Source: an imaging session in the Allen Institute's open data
# One picture leaves the inhibitory cells of visual cortex more active than the others do

A mouse watches a photograph flash on and off, with half a second of grey between flashes. One might expect the inhibitory neurons of its visual cortex to answer each flash and then return to rest. In this mouse there was no single resting level. While one of eight familiar photographs was being repeated, about 500 of 804 inhibitory cells stayed more active than under most of the others, straight through the grey gaps. The shift was about four times the population's response to a repeated flash. That photograph happened to be the last of the task, and a similar pattern of activity lasted for another 73 seconds on a blank screen, whether as a trace of the picture or as a state that blank screens favour.

Two other slow processes moved nearly all the cells together: irregular swells a few seconds apart, on which the mouse's stray licks rode, and longer plateaus that collapsed when it detected a change. Against this background, shallow and deep cells took turns within each flash cycle.

## The circuit and the experiment

Cortical inhibition comes from several families of cells. Parvalbumin (PV) cells inhibit the bodies of excitatory neurons, and somatostatin (SST) cells inhibit their dendrites. Cells containing vasoactive intestinal peptide (VIP) mainly inhibit SST cells, which inhibit them in return. Layer 1, at the surface, has further types of its own. Because these families act on one another, a stimulus can lower inhibitory activity as well as raise it.

Here all the families carried the calcium indicator jGCaMP8s, and none was separately labelled. Every assignment to a family below is therefore a guess. The cells lay in a patch of primary visual cortex 400 µm wide, at eight depths from 42 to 333 µm, each imaged 9.5 times a second. Activity is given as percentage change in fluorescence (ΔF/F), and differences as percentage points.

The mouse, a female of six and a half months, was at the familiar-picture stage of an Allen Institute change-detection task. A picture appeared for 250 ms every 750 ms, and licking when it changed earned water. In an hour she detected 123 of 231 changes (53%), typically in 0.51 s, and licked to 14% of comparable repeats. On 170 occasions a flash was left out. Five minutes of grey preceded and followed the task, and ten showings of a 30-second film ended the session. Running and pupil records were not available. Pictures are named by their catalogue numbers, and shading in the figures is the standard error.

## 1. The picture sets a standing level of activity

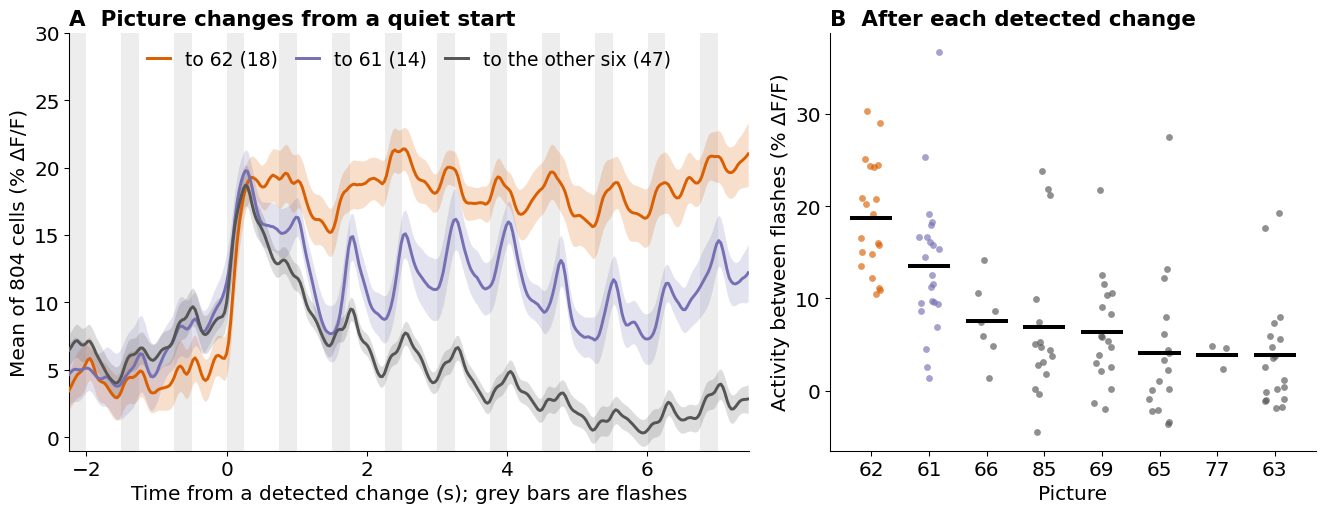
Detected changes to different pictures began alike, with a jump in population activity. After six of the pictures, activity drained away over several seconds. After picture 62 it stayed up. At the end of the grey gaps, from the third to the tenth flash, the population stood at 18.7% under picture 62 and 5.4% under those six. Picture 61 was intermediate, at 13.5%. By comparison, a single repeat of picture 62 moved the population by only 3 points.

Relative to the ordinary six, picture 62 raised 498 cells and lowered 21. The rise was 5 points at the shallowest depth and peaked at 22 points at 211 µm. It appeared in each third of the hour, and after missed changes too, when both levels were higher (27% and 15%). It exceeded all of 5,000 shuffles of the picture labels. Drinking does not explain it, since the mouse made a median of 16 licks after detecting either kind of picture. Nor does light from the surrounding mesh of fibres, the neuropil: with that signal subtracted in full, 303 cells were still raised. A posture or eye position peculiar to this picture cannot be excluded.

The raised level did not need each flash to sustain it. When a flash of picture 62 was left out, the population went from 25% to 29%, where a fading indicator signal would have fallen. More generally, the pattern across cells identified which of the eight pictures was being repeated on 85% of omissions, more than a second after it was last seen (chance is 12.5%). Lingering calcium probably carries much of that, since noisier estimates of the cells' spiking gave only 39%.

The ordinary pictures may lower activity as much as picture 62 raises it. Outside the plateaus described below, the population stood at 19% under picture 62, 6% under the six and 13% on the opening grey screen, though slow changes in brightness make the last figure approximate.

One possible mechanism is that most pictures leave behind a suppression that takes seconds to wear off, and picture 62 does not. In agreement, omitting one of the six ordinary pictures let the population climb from 11% to 17%. Alternatively, picture 62 may start a self-sustaining excitation. The pictures themselves were not available, so the responsible feature is unknown, and it may be special to the part of the scene that this patch sees.

## 2. Shallow cells fill the gaps and deep cells follow the flashes

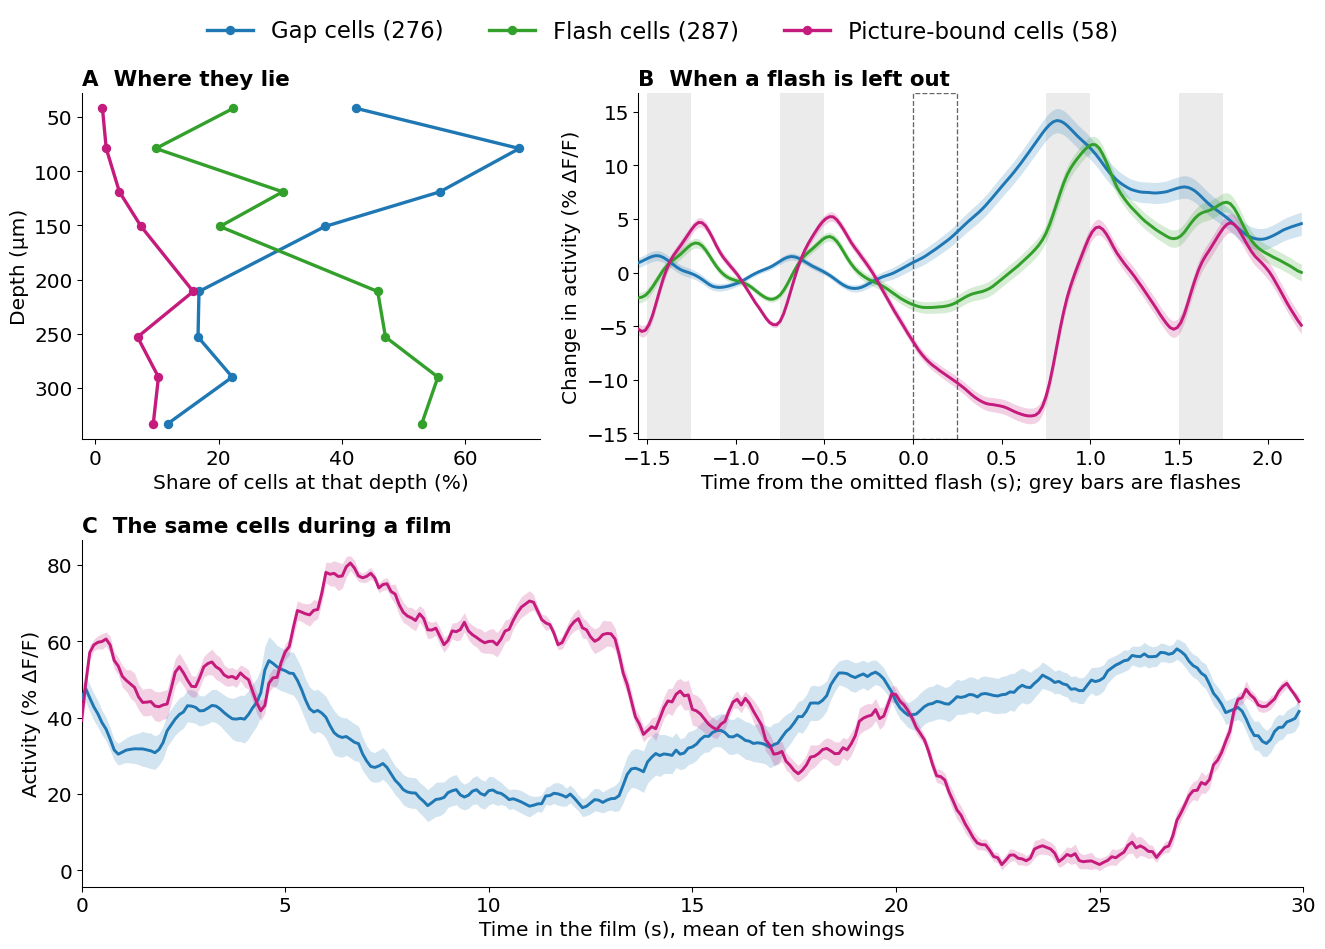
Within each cycle, 345 cells (43%) were driven by the flash. They began rising within about 50 ms and peaked near 300 ms. Another 276 (34%), called gap cells here, climbed during the grey interval and turned downward shortly after the next picture appeared. The remaining 183 did neither reliably.

Depth sorted them. At 42 and 79 µm, 57% of cells were gap cells and 17% were flash-driven. Below 200 µm the proportions reversed, to 17% and 61%. Gap cells were commonest at 79 µm, where they made up 69%. The gradient survived full subtraction of the neuropil.

When a flash was omitted, 397 cells rose, including 223 of the gap cells. Gap cells gained 11 points on average and kept climbing until the next picture arrived. VIP cells are known to ramp in this way between familiar pictures and through omissions (Garrett and colleagues, 2020, eLife), so many gap cells are probably VIP cells. The behaviour probably extends to other types, however, since 42% of cells at 42 µm, in layer 1, were gap cells. The ramp need not be a prediction. It began before the missing flash was due and passed smoothly through that moment, as recovery from inhibition would.

The flash-driven cells divided further. In 58 of them, activity kept falling throughout an omission. These picture-bound cells lay mostly below 200 µm (44 of 58). They averaged 6% on the opening grey screen and 18% during the task. The other 287, called flash cells, levelled off or began to climb again when the picture failed to come. The boundary is a cut through a continuum, but SST cells are plausible candidates for the first group and PV cells for much of the second.

## 3. A film pulls gap cells and picture-bound cells apart

The film gave an independent test of groups defined by the flashes. Over its whole length, the average time courses of gap cells and picture-bound cells were opposed (correlation −0.70). Two passages, picked by eye, show this best. Between seconds 6 and 13, picture-bound cells stood at 67% and gap cells at 22%. Between seconds 22 and 27 they exchanged places, with picture-bound cells at 5% and gap cells at 51%. All 58 picture-bound cells preferred the first passage, and 86% of gap cells preferred the second. Across all 804 cells, the response to an omitted flash predicted which passage a cell would prefer (rank correlation 0.62).

An omission thus draws on a general property of these cells, one that also shows in a film with no flash rhythm. Other work found that SST cells prefer high contrast and VIP cells low contrast (Millman and colleagues, 2020, eLife). A good guess is that the second passage offers this patch of cortex little contrast, much as a grey screen does.

The evidence that one group directly silences the other is weaker. Their fluctuations from one showing to the next were unrelated (0.04), and over the task they rose and fell together (0.51). Nor does a lull in picture-bound cells explain the standing level under picture 62. They were least active under picture 61, and supplied 21 of the 38 cells that it lowered. But as a group they were no less active under picture 62 than under the ordinary six.

## 4. A pattern like the last picture's lasted 73 seconds on a blank screen

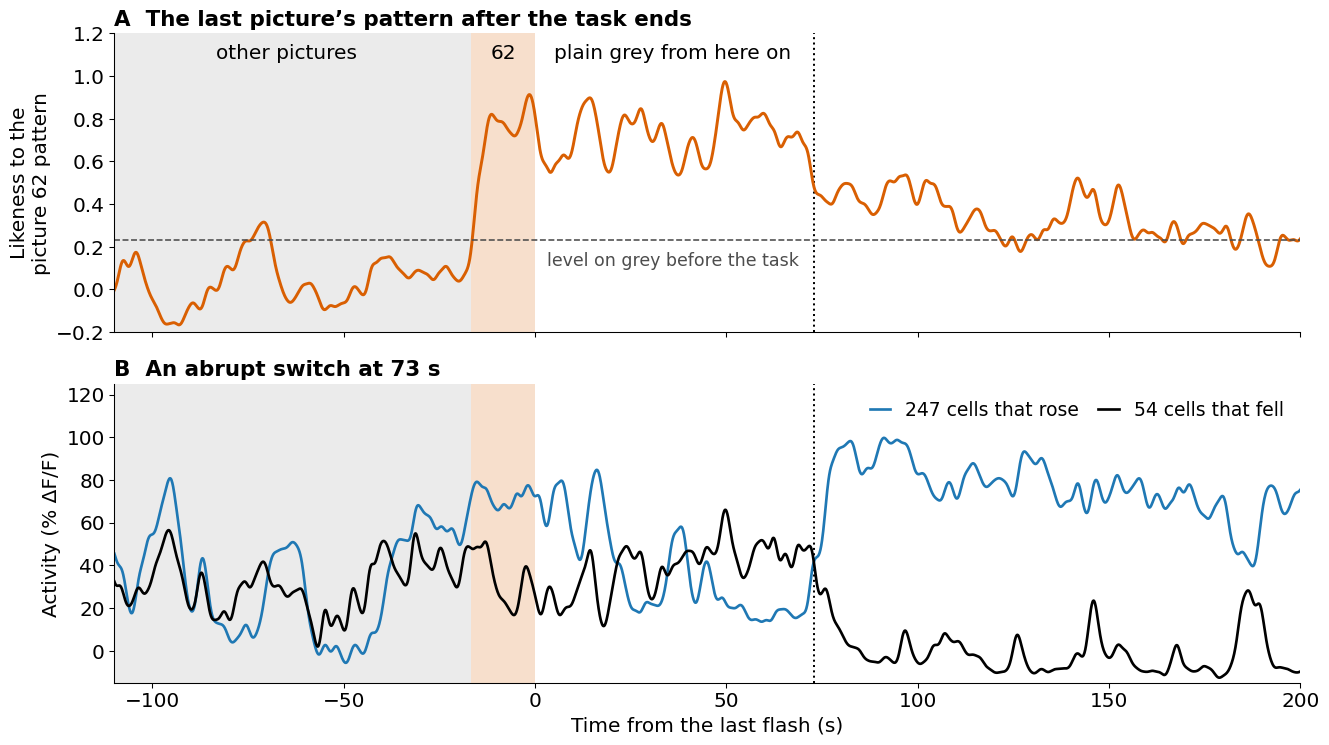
The task ended with 17 seconds of picture 62. The population's likeness to that picture's between-flash pattern can be scored on a scale set by other runs of the task. It averaged 0.79 while picture 62 was repeating and 0.04 under the other pictures. For the first 70 seconds of blank screen it averaged 0.72, with no downward trend. Slow drift is an unlikely cause, since other pictures in the task's final minutes scored only 0.07.

At 73 seconds, with no scheduled event and no lick, the network switched within a few seconds. In all, 247 cells rose by more than their usual range of fluctuation (one standard deviation), and 135 of these were gap cells. Another 54 fell by as much, 45 of them deeper than 200 µm. The likeness averaged 0.32 for the rest of the grey period.

The switch looked much like the start of one of the plateaus described below, which are probably bouts of running. Gap cells went from 23% to 66%, and the cells that gained most were those that gain on plateaus (correlation 0.7). A plateau was not always enough to erase the pattern, however, since the first 20 seconds of grey were also spent on one.

The circuit may have held a trace of the last picture until the mouse's state changed. But it happened once, and there is a plainer reading. Picture 62 may simply be the picture that leaves the circuit closest to its blank-screen condition. On the opening grey screen, before any picture had been shown, the likeness averaged 0.23 and climbed from 0.09 in the first minute to 0.36 in the last, though it never reached the level seen after the task. Sessions that end on other pictures could decide between these readings.

## 5. Stray licks ride on slow swells

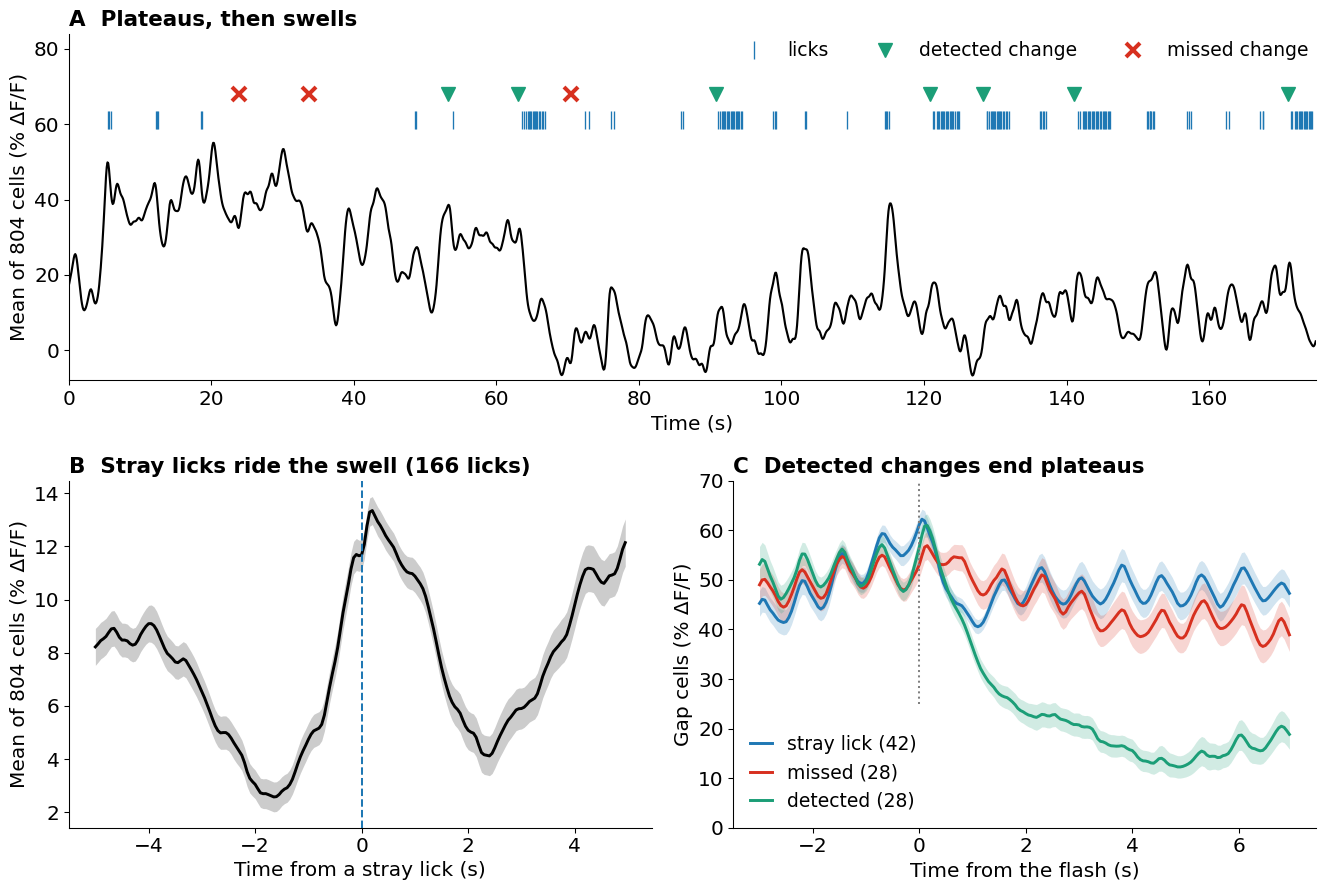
For 64% of the task the network was in a quiet state, with gap cells below 20%. Even then it swelled and subsided by about 11 points every few seconds. The median interval was about 5 s, but ran from 4 to 8 s depending on how much fine detail was counted. The spacing was barely more regular than that of smoothed noise, so the swells are not a clock. Nine cells in ten took part, and three in four still did after full neuropil subtraction. Blood-flow artefacts measured elsewhere average around 1% at the onset of running (Yogesh and colleagues, 2025, eLife), much smaller than these swells.

Of 166 isolated stray licks in the quiet state, 90% fell in the upper half of a swell, against 49% when lick times were shifted by whole flash cycles. The cells led the tongue. They left their trough about 1.6 s before the lick and were halfway up 0.5 s before it. Across the task, a repeated picture drew a lick 7% of the time when the population had been falling most steeply beforehand, and 23% of the time when it had been rising most steeply. This held at matched times since the last lick, although it added little to what that waiting time already predicted.

The swells did not require licking or the task. On the opening grey screen they were about as large and as frequent, and only 26% were accompanied by a lick. During the task 75% were, against 58% expected by chance. Task swells without a lick were nearly as large as those with one, at 10 against 11 points.

Brief rises in arousal are a plausible source. Noradrenaline-releasing axons in cortex are known to follow rapid pupil dilations (Reimer and colleagues, 2016, Nature Communications). Unrecorded fidgeting could produce the same picture. A swell may therefore prompt a guess, or swell and lick may both belong to one bout of movement. The link with true detections was small and not statistically reliable: 46% of changes were detected on the steepest falls and 58% on the steepest rises.

## 6. Plateaus lift nearly every cell, and detections end them

For 18% of the task the network sat on a plateau, with gap cells above 35%. The 48 plateaus longer than three seconds lasted a median of 12 s and at most 42 s. The population averaged 40% on them, against 7% in the quiet state, with 712 cells raised and only 15 lowered. Gap cells gained 46 points, flash cells 20 and picture-bound cells 12. Picture 62 acted differently, lifting flash cells (17 points) at least as much as gap cells (14).

On a plateau the flash cells' response nearly doubled, from 4.3 to 8.0 points, and so did the gap cells' ordinary ramp. The omission response did not grow. Nor did the share of changes detected, at 50% on plateaus and 54% off them.

A detected change ended the plateau within a few seconds in 26 of 28 cases. Plateaus ended after only 9 of 28 missed changes and 10 of 42 stray licks, no more often than after an ordinary flash (about one time in three). The plateaus are probably bouts of running that stop when the mouse drinks. Running is known to raise VIP, SST and PV activity together during visual stimulation (Pakan and colleagues, 2016, eLife). What looks like inhibition of these cells by reward may therefore be the mouse coming to a halt.

## 7. The cells register changes that the mouse misses

A new picture raised the 345 flash-driven cells by 13.4 points, against 5.6 for repeats after a similar pause in licking. In the whole population, 528 cells responded more to a change and 7 responded less. The extra response was gone by the third flash.

A pause did little to bring it back. After an omission the same old picture was followed by a rise of 10.5 points, but the cells were already climbing when it arrived. Allowing for that head start and for the indicator's decay, the step at the flash was at most a quarter larger than usual, whereas a change doubled it. Adaptation to the particular picture, perhaps at the incoming synapses, would account for this if it outlasts one missing flash. There was no comparable fatigue over the hour. In the quiet state, flash cells responded with 4.4 points in the first quarter and 5.5 in the last.

The mouse had two blind spots. She detected 23 of 28 changes to picture 61, but only 7 of 28 to picture 66 and 3 of 30 to picture 77. Her flash-driven cells did not share them. Changes to pictures 61 and 77 evoked almost equal responses in these cells (12.5 and 12.0 points), and the first flash was enough for the population to identify picture 77 on 26 of the 27 misses. Over all pictures, missed changes evoked only modestly less than detected ones, 12.0 against 14.6 points.

The population as a whole did respond least to the two neglected pictures, with about 7 points against 10 for picture 61, partly because detection itself comes with extra activity. Still, the change was clearly registered in this patch, so the failure may have lain in how later stages used it.

## A few unusual cells

Four picture-bound cells, at 211 and 290 µm, were at or below baseline on both grey screens and averaged about 20% during the task. Under picture 62 they dropped to about baseline or below, as though the screen were blank. They could belong to a small subset that holds the others down under ordinary pictures. But three of them were also silent under one other picture, so they may just be selective.

Another cell at 211 µm reached 101% under picture 62 and only 7–33% under the rest. Ten seconds after that picture had been replaced, it still stood at 39%, against 12% after other pictures. The population as a whole lost the difference in about five seconds. This cell may have slow intrinsic currents, or it may just clear calcium slowly.

Three cells at 290–333 µm dipped when the population swelled on the opening grey screen, the clearest with a correlation of −0.72 (about half that before neuropil subtraction). They largely lost this opposition once the pictures began. They could be targets of the cells that arousal excites, with that inhibition masked once visual drive arrives.

